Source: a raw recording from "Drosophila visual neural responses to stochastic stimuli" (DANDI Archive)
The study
The authors image neurons of the motion-detection circuit in the optic lobe of living fruit flies during visual stimulation. They alter ion channel expression in single cell types to ask how the timing of inputs to the direction-selective T4 and T5 cells relates to the speed tuning of motion detection. Mi1 is an excitatory medulla input to T4, which responds to light edges.

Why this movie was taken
It is one of many recordings covering controls and different manipulations, and was not chosen for what it shows. This female fly carries RNAi against the potassium channel slowpoke in Mi1. Mi1 neurons express GCaMP6f (brighter when calcium rises), imaged by two-photon microscopy at 930 nm. One greyscale fluorescence panel; structures are not labelled. The session used visual stimuli, but what was shown during this clip is not stored. Stripes or uniform flicker are probably stray stimulus light. The clip is an excerpt of 59.69 s (195 frames, 4 raw frames averaged, about 0.31 s per frame), assuming the stated 13 Hz; the series header says 3 Hz. Frames appear already motion-corrected, so jumps or black margins may occur; bleaching is uncorrected. Lightly smoothed, fixed contrast, enlarged 2x. Scale not recorded; orientation may be rotated or mirrored.

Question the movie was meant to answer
How does calcium in Mi1 neurons with slowpoke RNAi vary over time during visual stimulation?

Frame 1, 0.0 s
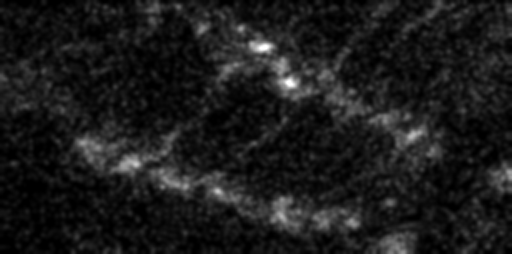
Mi1 neurons are columnar cells of the fly medulla, one per visual column, so neighbouring cells sample neighbouring points in space. From other work, Mi1 gets much of its input from L1. Light lowers L1's inhibitory glutamate release, so Mi1 depolarizes to brightening, calcium enters, and its terminals in layer M10 release acetylcholine onto T4 dendrites. Slowpoke is a calcium-activated potassium channel that helps repolarize membranes. Its knockdown might therefore change how quickly Mi1 responses rise and decay, and so the timing T4 uses to compute motion.

Here the Mi1 arbors form two roughly parallel bands, each made of clumps that probably belong to individual columns or small groups of them. Thin neurites cross the dark gap between the bands, as expected of axons linking arbors in different layers, and other fine processes leave the far side of the upper band. The bands are probably two of the known Mi1 layers (M1, M5, M9–10), but I cannot assign them from this frame.

GCaMP6f signal is dim in most arbors, with two neighbouring hot spots in the upper band and more even, moderate signal in the lower one. These spots could be active terminals, or simply denser or better-labelled arbor; only their change over time will separate the two.

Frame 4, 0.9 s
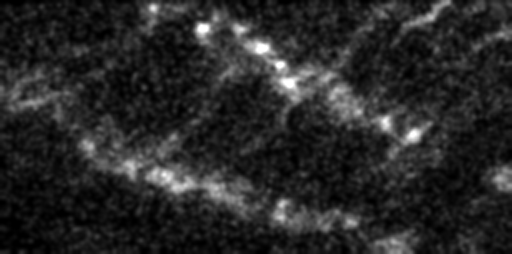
The Mi1 arbors of both bands brighten within the first 0.3 s and mostly stay bright to 0.9 s. The upper band gains about 70–85% and the lower band less, roughly 45% toward the end nearest an outlying arbor (the near end) and 20% toward the far end. Depolarization of a Mi1 cell would be expected to reach its arbors in both layers, so this fits whole-cell calcium entry. Several separate clumps brighten, at both ends of the upper band and between the two original hot spots, so several columns may have depolarized together, as they would if L1 inhibition fell across neighbouring points in space. Calcium entering through voltage-gated channels would then lift GCaMP6f quickly.

Over the same interval, thin neurites beyond the upper band become clearer, and one crossing the gap changes its visible course. Axons do not rewire in under a second, so the brain probably shifted slightly through the focal plane, and part of the rise may be structure coming into focus.

The two original hot spots persist but gain only about a quarter, less than the arbor around them, which favours dense or well-labelled arbor, though sustained calcium remains possible. No slowpoke effect can be read from this.

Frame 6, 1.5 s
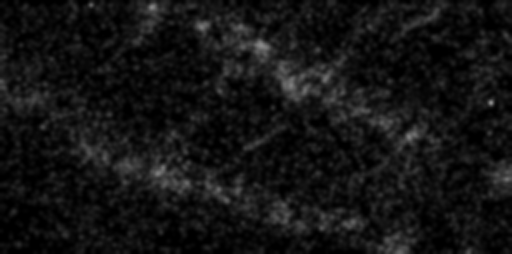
Mi1 arbors in both bands lose GCaMP6f signal together, by about 30% at 1.2 s and by two thirds at 1.5 s. Calcium falling across many columns could do this: when light dims, L1 is expected to resume inhibiting Mi1, calcium entry stops, and GCaMP6f can lose much of its signal within a few hundred milliseconds. The near-equal loss in both layers fits whole-cell repolarization, and it mirrors the rise just before, which also involved both layers. Two larger rounded bodies beyond the bands dim as well, by more than half.

Focus remains a rival for part of the drop. Thin neurites beyond the upper band fade too, while a short straight neurite segment in the gap grows clearer and another appears below the far end of the upper band. A general calcium fall would not reveal new processes, so a small focal shift probably adds to it.

The upper-band hot spots fade with the rest, so dense label alone does not set their brightness. With movement and calcium mixed, this decline cannot serve as a slowpoke-dependent decay time.

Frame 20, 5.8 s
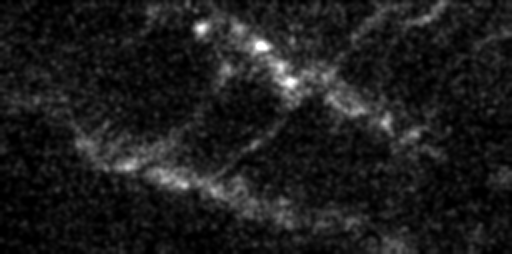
Mi1 arbors go through three brief rises here, with both layers taking part each time. Their GCaMP6f signal is lowest at 2.5 s, rises in both bands by 3.1 s, halves by 3.7 s, rises again to 4.6 s, drops by about 40% within 0.3 s, then climbs to its highest level of the interval at 5.8 s. Joint rises across many columns could reflect whole-cell depolarization, as when brightening relieves L1 inhibition. The stimulus is unknown, and three peaks about 1.2 to 1.5 s apart do not establish a rhythm.

The strongest upper-band clumps reappear where they had dimmed, suggesting fixed, densely labelled arbors or varicosities whose signal varies.

Movement still contributes. The two rounded bodies beyond the bands, which had brightened and dimmed with the arbors in the first 1.5 s, now change much less than the arbors do. At 5.8 s a beaded neurite spans much of the gap, along a course different from the segment at 1.5 s, and the arbors look sharper. Refocusing of thin arbors may therefore make much of these quick peaks, and none of the falls can be taken as a slowpoke-dependent decay time.

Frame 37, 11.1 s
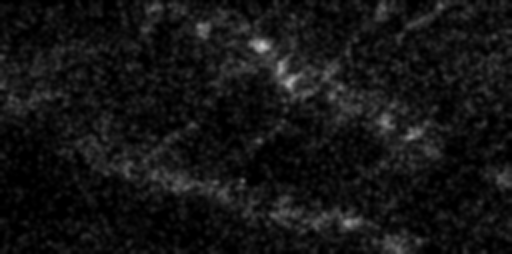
The Mi1 population reaches peak calcium near 7.1 s and then seems to settle onto a lower plateau before losing it by 11.1 s. GCaMP6f steps up in both layers between 6.5 and 6.8 s, peaks at 7.1 s, stays high to 8.0 s, falls by more than a third in 0.3 s to 8.3 s, recovers in both layers at 8.9 s, then declines to a low level almost everywhere by 11.1 s. The peak noted at 5.8 s was therefore an early part of a longer high phase. In other flies, Mi1 answers a 5 s light step with a transient that decays to a plateau within 2 s (PMC6845231), and a course of this kind would fit, although the stimulus here is unknown.

The two rounded bodies beyond the bands brighten with the arbors. The one past the lower layer roughly triples and then fades gradually to 11.1 s, without a trough as deep as that of the arbors at 8.3 s. The slow decline is therefore probably calcium, while the brief trough may include refocusing of thin arbors. By 11.1 s the central gap neurite breaks into fragments while another segment and a clump at the far end of the lower band stand out, so movement also touches the last step.

Without stimulus timing or a control, the movie cannot separate sustained input from slower repolarization without slowpoke.

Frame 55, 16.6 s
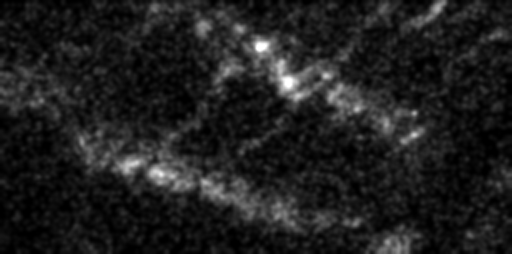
Mi1 cells stay mostly at low calcium for about 4 s, then appear to depolarize together. Small rises in both layers at 11.4, 13.2 to 13.5 and 14.2 to 14.5 s interrupt the low phase, and GCaMP6f drops abruptly to its lowest level of this interval at 14.8 s. It has already recovered at 15.1 s, rises further in both layers by 15.7 s, sags at 16.3 s and climbs again by 16.6 s, when discrete clumps stand out in the lower band.

The last step is the better candidate for whole-cell calcium entry. The rounded body past the lower layer stays dim until 16.0 s and then doubles by 16.6 s, and one gap neurite keeps much the same course at 12.0 and 15.7 s while the arbors around it become brighter. Both gap neurites nearly vanish at 14.8 s, so that one-frame minimum, and the jump out of it, probably owe much to focus.

Relief from L1 inhibition could drive the rise. Its continued growth suggests sustained or repeated input, but slower repolarization after slowpoke knockdown remains only a possibility.

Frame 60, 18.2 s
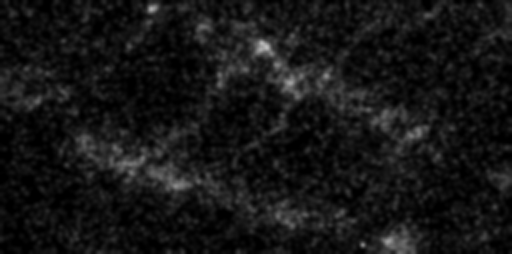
Mi1 cells hold raised calcium for nearly another second, then appear to repolarize together. GCaMP6f peaks in both layers around 17.2 to 17.5 s, when two neurites crossing the gap also stand out, and drops steeply over the next 0.6 s.

This is the strongest candidate so far for a real calcium fall. The central gap neurite keeps its course from 16.9 s, is still distinct at 17.8 s while the lower-layer arbors have already dimmed, and remains traceable at 18.2 s, so a large focal shift is unlikely. Renewed L1 inhibition would close calcium channels, while pumps and GCaMP6f unbinding would limit how fast the signal falls. The brightest upper-band clumps fade later, perhaps because calcium clears more slowly there or because slight tilt dims the layers unequally.

The high phase, from about 15.7 to 17.5 s, resembles the earlier one of about 2 s. This could reflect stimulus timing, but two episodes do not prove it, and any slowpoke effect still needs a control.

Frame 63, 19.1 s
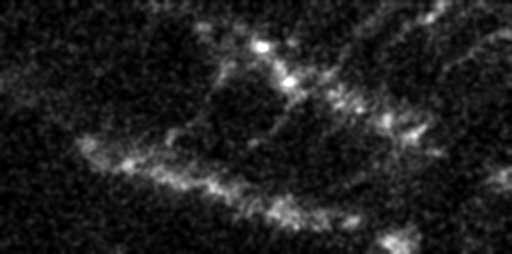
The Mi1 population gains calcium again after only a brief dip, this time most strongly in columns toward the far end. GCaMP6f recovers partly by 18.5 s, in the two upper-band hot spots and equally in the near part of the lower layer, and then rises much more steeply between 18.8 and 19.1 s. From 18.2 to 19.1 s the far halves of both layers grow about 2.5 to 3 fold, against less than 2 fold for the near halves. Matching behaviour in both layers fits columns responding at slightly different times, as neighbouring points in space might be stimulated in turn, though tilt could also favour one end.

The early part is less trustworthy. At 18.5 s one gap neurite becomes traceable almost to the lower layer while the central one nearly disappears; at 18.8 s the central one returns, so the plane was probably shifting. At 19.1 s fine processes beyond the upper band also sharpen and the gap neurites end in small swellings, so refocusing probably enlarges even the late step.

The rounded body past the lower layer kept about half its peak signal through the dip, well above its level before 16 s. The dip is therefore better read as an interruption of one high phase than as a full return to low calcium. A slowpoke effect on rise time still cannot be read.

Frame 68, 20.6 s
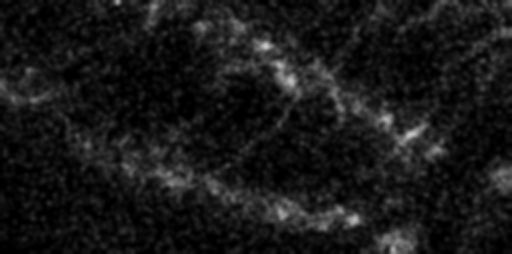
The Mi1 population reaches peak calcium at about 19.4 s and then appears to repolarize gradually over the next 1.2 s. GCaMP6f fades in both layers, first toward the near end: by 20.3 s the near part of the lower layer has lost half its peak, while the far part of that layer and the far upper clumps remain clearly bright. Near and far ends differ in the same sense in both layers, so the columns toward the far end probably hold calcium longer, perhaps because their patch of visual space stays bright longer. Tilt remains possible.

The central gap neurite stays traceable for most of the decline, which favours a real calcium fall through about 20.3 s. The rounded body past the lower layer also declines steadily, to less than half its peak by 20.6 s. By then the central neurite is a longer, cleaner line, the other main gap neurite is lost and a branch stands out in the upper band, so the plane has probably shifted and the last step is less reliable.

This fall looks slower than the previous 0.6 s one, but gradual dimming of input could explain that as well as slowpoke loss.

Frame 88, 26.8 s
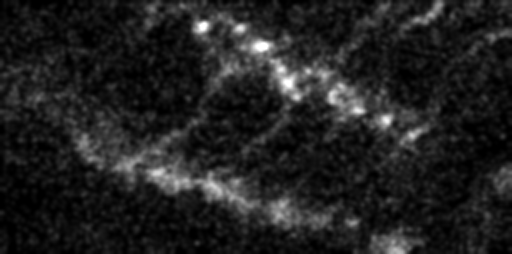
The Mi1 population appears to stay at low calcium for about 4 s and then depolarize together. GCaMP6f falls in both layers by 20.9 s, with a few upper-layer clumps rebounding at 21.5 s. It then stays low to 25.5 s apart from a brief, shared rise at 24.0 to 24.3 s, and climbs from 25.8 s, strongly between 26.5 and 26.8 s. Recovery of the same clumps argues against bleaching as the cause of the dim phase.

The last step is a good candidate for whole-cell calcium entry: the central gap neurite follows nearly the same course at 25.8 and 26.8 s while arbors brighten in both layers, and the rounded body past the lower layer, flat through the 24.3 s rise, doubles. Focus probably contributes, since the central neurite was almost lost at 23.7 and 24.6 s, and a second one becomes continuous between the layers only at 26.8 s. The far end of the lower layer gains little, through weaker or later local input or tilt.

Relief from L1 inhibition could drive the rise. It builds over roughly 1.2 s, but with focus mixed in this cannot be read as a slowpoke effect.

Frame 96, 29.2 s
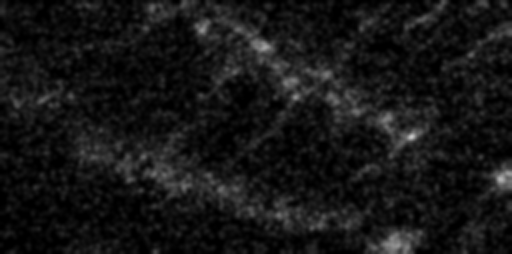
The Mi1 population seems to hold raised calcium for about 2 s, then lose most of it abruptly. GCaMP6f stays elevated in both layers through 28.9 s, dipping at 27.7 and 28.3 s, and falls by more than half almost everywhere by 29.2 s. Those dips are poor evidence for separate calcium events: gap neurites break up or blur as they occur, and more of their course reappears at 28.0 s, suggesting small focal shifts. During the plateau the far ends keep gaining while the near ends hold, so columns toward the far end may be responding later; tilt is the rival.

The final drop fits shared repolarization. The central gap neurite keeps its course, and two bright bodies beyond the bands, which had also brightened with the arbors, dim by about a third, less than the arbors. An equal loss of collected light would have dimmed them alike, and bleaching would not be so sudden. Yet the other gap neurite fades and a new short segment appears, so refocusing may steepen the fall in thin arbors. Slowpoke knockdown evidently does not prevent fast signal loss, but its effect on decay remains unmeasurable here.

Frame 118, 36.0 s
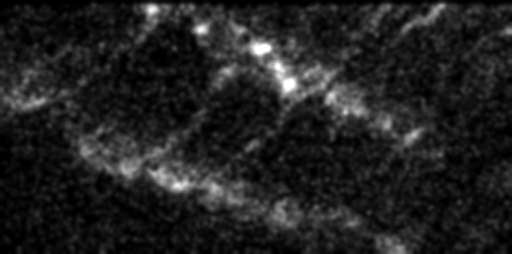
Mi1 calcium stays partly raised in columns toward the far end until about 31 s, falls to a low phase of about 4 s, and then rises abruptly at 36.0 s. From 29.5 to 30.8 s the far halves of both layers recover to well above the near halves, and both rounded bodies beyond the bands stay bright. All of these dim together by 31.4 s. Agreement between matching ends of two layers could mean that those columns still receive visual input, but the central gap neurite is lost at 30.5 s, so tilt or a focal shift remains possible.

Arbors in both layers brighten briefly at 34.8 s and return to low from 35.1 to 35.7 s. Then, within a single 0.3 s frame, GCaMP6f grows about 2.5 fold in both layers at 36.0 s. Clumps brighten in place, as calcium entering fixed arbors would make them do, and the body past the lower layer nearly doubles, so calcium entry, perhaps driven by relief from L1 inhibition, probably explains much of the step. Both gap neurites sharpen at once, however, so refocusing likely adds to it. The other body is still faint at 36.0 s.

Any slowpoke effect on the rise remains unresolved.

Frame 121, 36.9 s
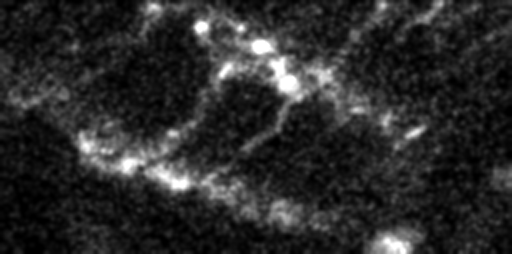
The Mi1 population probably stays depolarized and gains more calcium, continuing the rise seen by 36.0 s. GCaMP6f dips slightly in several upper-layer clumps at 36.3 s, then climbs through 36.6 and 36.9 s, and the same upper clumps and the near half of the lower layer brighten in place. Growth in both layers fits calcium entering whole cells, perhaps under sustained or repeated relief from L1 inhibition.

The gain is not uniform, however. By 36.9 s both gap neurites become almost continuous between the layers, while the diffuse arbor farther along the upper layer and the outlying arbor beside the near end of the lower layer dim. A shared calcium rise would not dim some arbors, so a focal shift or tilt probably adds to the last step, although local input differences are possible. A rounded body at the far end of the lower layer also brightens and broadens; I cannot tell whether it is arbor or soma.

The slow build-up cannot be credited to slowpoke loss.

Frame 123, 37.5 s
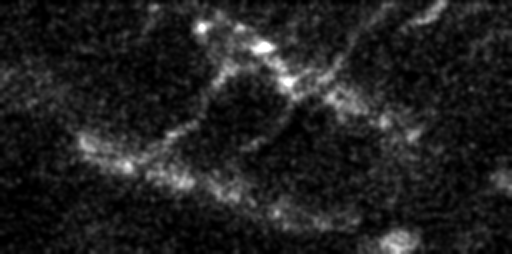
The Mi1 population probably begins to repolarize, losing calcium over about 0.6 s after its peak at 36.9 s. GCaMP6f drops in both layers by 37.2 s, in the bright upper clumps and the near half of the lower layer, and the lower layer dims further by 37.5 s. Renewed L1 inhibition could close calcium channels and produce this shared fall. The gap neurite closer to the near end stays traceable along much the same course while neighbouring arbors dim, which supports a real calcium decrease.

Focus or tilt contributes too. The other gap neurite loses its lower part, while a process beyond the upper layer becomes continuous and the diffuse arbor farther along that layer regains signal. That recovery strengthens the earlier suspicion that movement inflated the 36.9 s peak, so part of this fall may simply reverse it.

A few upper clumps remain bright, so calcium may not yet be at its low level. Any slowpoke effect on decay remains unresolved.

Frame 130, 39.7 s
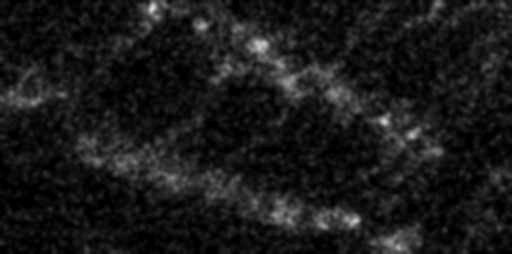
The Mi1 population probably continues to repolarize, with one partial rebound, to an intermediate calcium level. GCaMP6f falls in both layers by 37.8 s, recovers in part by 38.5 to 38.8 s, most clearly in the upper-layer clumps, and drops again by 39.1 s. The two main upper clumps dim and rebrighten in place, and the gap neurite farther from the near end keeps its course through 38.2 s, so the first fall is probably a real calcium decrease. A brief return of excitatory drive could explain the rebound, though the other gap neurite also reappears then, so refocusing may contribute.

After 39.1 s the near and far ends part company. By 39.7 s both gap neurites are nearly lost, and the outlying arbor beside the near end sharpens into a loop-like process, which points to movement. Yet the far ends of both layers hold or gain signal, as they did late in the high phases around 20 and 30 s. Columns there may simply respond later or longer, and this movie cannot decide between that and a recurring tilt. The stepwise decline therefore gives no usable decay time for slowpoke knockdown.

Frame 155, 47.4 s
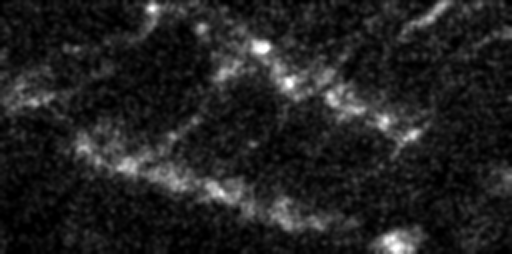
The Mi1 population holds intermediate calcium to 40.9 s, loses it abruptly, and depolarizes again only after a low phase of about 5 s. Calcium had not yet settled at 39.7 s: GCaMP6f stays moderately raised in both layers, then more than halves within 0.3 s at 41.2 s, and the gap neurites and both rounded bodies beyond the bands dim at the same moment. So shared a fall fits renewed L1 inhibition, though refocusing may steepen it. The arbors stay dim, with one small rise at 41.8 to 42.2 s, reach their lowest level at 44.3 s, and brighten briefly at 45.2 to 45.5 s, mostly in upper-layer clumps.

From 46.2 to 47.4 s signal in both layers nearly doubles. The body past the lower layer grows about fourfold over the same second, far more than at 45.5 s, so this later rise is the better case for shared calcium entry and that body may be Mi1 tissue. Clumps brighten in place after the dim phase, so bleaching does not explain it.

Tilt or a focal shift still contributes: the far tip of the lower layer ends dimmer than at 39.7 s, while a process beyond the upper layer sharpens. Slowpoke's effect on rise or decay is unresolved.

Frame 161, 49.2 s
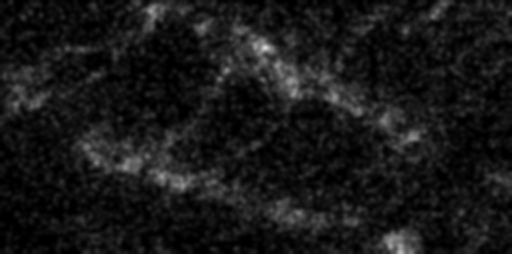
The Mi1 population probably stays depolarized for about 1.5 s and then repolarizes abruptly. GCaMP6f remains high in both layers through 48.9 s, apart from a modest sag at 48.3 to 48.6 s, mainly toward the far ends of the layers. Meanwhile the gap neurite nearer the near end becomes almost continuous, so slow refocusing probably reshapes this plateau.

Within the next 0.3 s, arbors in both layers, both gap neurites and the processes beyond the upper layer dim together. The neurites remain faintly traceable along their courses and no new process appears, which favours a shared calcium fall, perhaps from renewed L1 inhibition, over a large focal shift. The speed urges caution, however: GCaMP6f unbinds over a few hundred milliseconds, so such a steep one-frame loss may include a brief shift or a drop in collected light.

If mostly calcium, this loss again shows that slowpoke knockdown does not prevent fast recovery, but without a control it cannot show whether recovery is slowed.

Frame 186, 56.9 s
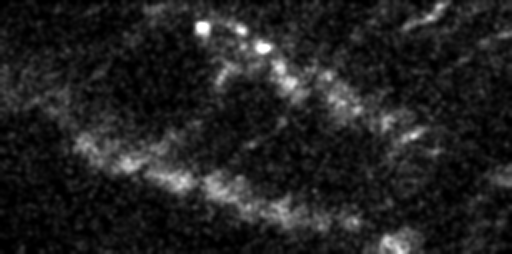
The Mi1 population keeps intermediate calcium for almost 2 s, loses it near 51 s, and depolarizes again about 5 s later. After the 49.2 s drop, GCaMP6f stays moderately raised in both layers to 50.8 s and falls to a low level by 51.4 s, when both rounded bodies beyond the bands also dim. Brief shared rises at 52.3 and 53.8 s fade within a frame or two and barely lift the bodies, so refocusing of thin arbors may account for much of them. The arbors reach their minimum at 54.5 s.

GCaMP6f then nearly doubles in one frame from 55.7 to 56.0 s, sags at 56.6 s and is high again at 56.9 s. This fits calcium entry into whole cells, perhaps on relief from L1 inhibition: upper-layer clumps and the lower layer brighten largely in place, and the body past the lower layer triples. Three compact spots toward the near end of the upper layer gain most, and one already leads at 55.7 s. They may be varicosities with strong calcium entry or dense label.

Movement still contributes, because processes beyond the upper layer sharpen while the outlying arbor and a clump near it stay dim or blur. The fall and later rise cannot be assigned to slowpoke loss.

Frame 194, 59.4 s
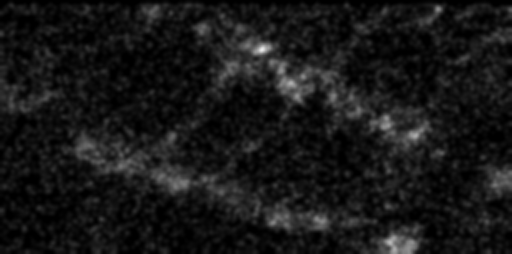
The Mi1 population probably reaches peak calcium near 57.2 s and then repolarizes together, with a partial rebound. GCaMP6f rises in both layers as the gap neurites become nearly continuous, stays high at 57.8 s, and falls by more than a third by 58.2 s. Both neurites remain faintly on course during that fall. The rounded body past the lower layer dims less, by about a quarter, so a loss of excitation or collected light alone is unlikely, and renewed L1 inhibition could explain it. That body had brightened with the arbors at this peak as at earlier ones, so it may well be Mi1 tissue in which calcium falls more slowly.

The rebound at 58.8 to 59.1 s, largely lost by 59.4 s, is stronger toward the far end: the leading near-end spot does not recover, while far upper arbors become brighter than during the peak. Columns there may respond later, as in earlier rounds, but the neurite nearer the near end reappears along a changed course, so tilt may contribute.

Across the movie, Mi1 calcium rises and falls jointly about every 10 s, with smaller, less regular changes in between. Without stimulus timing or controls, slowpoke's effect remains unresolved.

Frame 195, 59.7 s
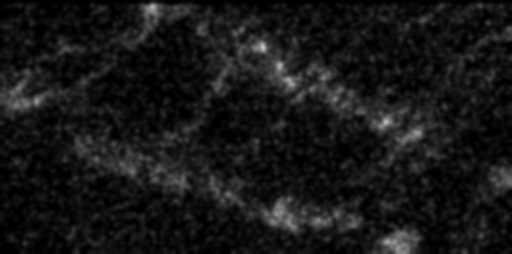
The Mi1 population probably stays near the lower calcium level it returned to by 59.4 s, and the brain most likely shifts or tilts through the focal plane rather than a new shared calcium event occurring. GCaMP6f changes in opposite directions. The brightest upper-layer spots and the near tip of the lower layer dim, while the far part of the lower layer gains signal and extends.

Meanwhile the outlying arbor beside the near end sharpens into a forked process, and thin neurites appear between it and a bright spot beyond the upper layer. The gap neurite nearer the near end also becomes traceable along a curved course. Neurites cannot grow in 0.3 s, and although local calcium entry could brighten the outlying arbor, a focal change explains all of these together more simply.

The movie therefore ends without a clean recovery from which to judge slowpoke's effect on decay.

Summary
Mi1 neurons link medulla layers within single visual columns. From other work, brightening relieves L1 inhibition, Mi1 depolarizes and calcium enters, and Mi1 excites T4. Slowpoke channels normally help Mi1 repolarize, so their loss could alter this timing.

Here, arbors in two layers rise and fall together about every 10 s. The movie opens in a high phase that ends at about 1.5 s; further high phases run from roughly 6 to 10.5, 16 to 21, 26 to 31, 36 to 41, 46.5 to 51 and 56 s onward. Within most of them GCaMP6f peaks early for 1–2 s, then sags to a lower, uneven level. The arbors are dimmest near 2.5, 14.8, 31.7, 44.3 and 54.5 s. Some rises build over a second, but others take one 0.3 s frame (36.0 and 56.0 s), as do several falls (1.5, 29.2 and 41.2 s). The same clumps dim and rebrighten in place, so bleaching does not explain the cycles. Shifts through the focal plane modify many fast changes.

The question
The movie answers this partly. Mi1 calcium varies in shared cycles of about 10 s, near half of each spent high, across columns and both layers. The two rounded bodies beyond the bands follow the same cycle, which supports real calcium change. Brief rises within the low phases (near 3.1, 4.6, 24.3, 52.3 and 53.8 s) lift the bodies less than the arbors, so focus may enlarge them.

A control fly and two other slowpoke-knockdown flies from this dataset also cycle at close to 10 s, so a repeating stimulus is likely. In other work, Mi1 answers 5 s light flashes with a transient that decays to a plateau (PMC6845231). What was shown here is still not recorded. Single clips with different imaging planes and unknown stimulus timing cannot give a slowpoke effect, and all durations depend on the uncertain frame rate.

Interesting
1. The 10 s cycle accounts for close to half of the variation in brightness, and secondary peaks (19.4, 38.8 and 59.1 s) fall inside its high phases. Alternating light and dark of about 5 s each would produce it. Confidence: high for the cycle, moderate for the cause. Test: align traces to the stimulus record and compare with darkness.

2. Columns toward the far end lag the others by about 1 s, in both layers, with the change coming at matching places along each. They are weak early in most high phases and outlast the near columns around 20, 30 and 59 s. Columns viewing different parts of the display could differ in timing, or the brain could tilt with each cycle. Confidence: moderate for the lag, low for the cause. Test: volumetric imaging with a calcium-insensitive red marker, and receptive-field mapping.

3. Fast frame-to-frame fluctuation is large here, about a quarter of the low-phase signal, against about 6% in the control clip. It is about 11% in one other knockdown fly and 23% in another, so it need not come from slowpoke loss; movement is a likely cause. Confidence: low. Test: the same red marker, in several controls and knockdowns.

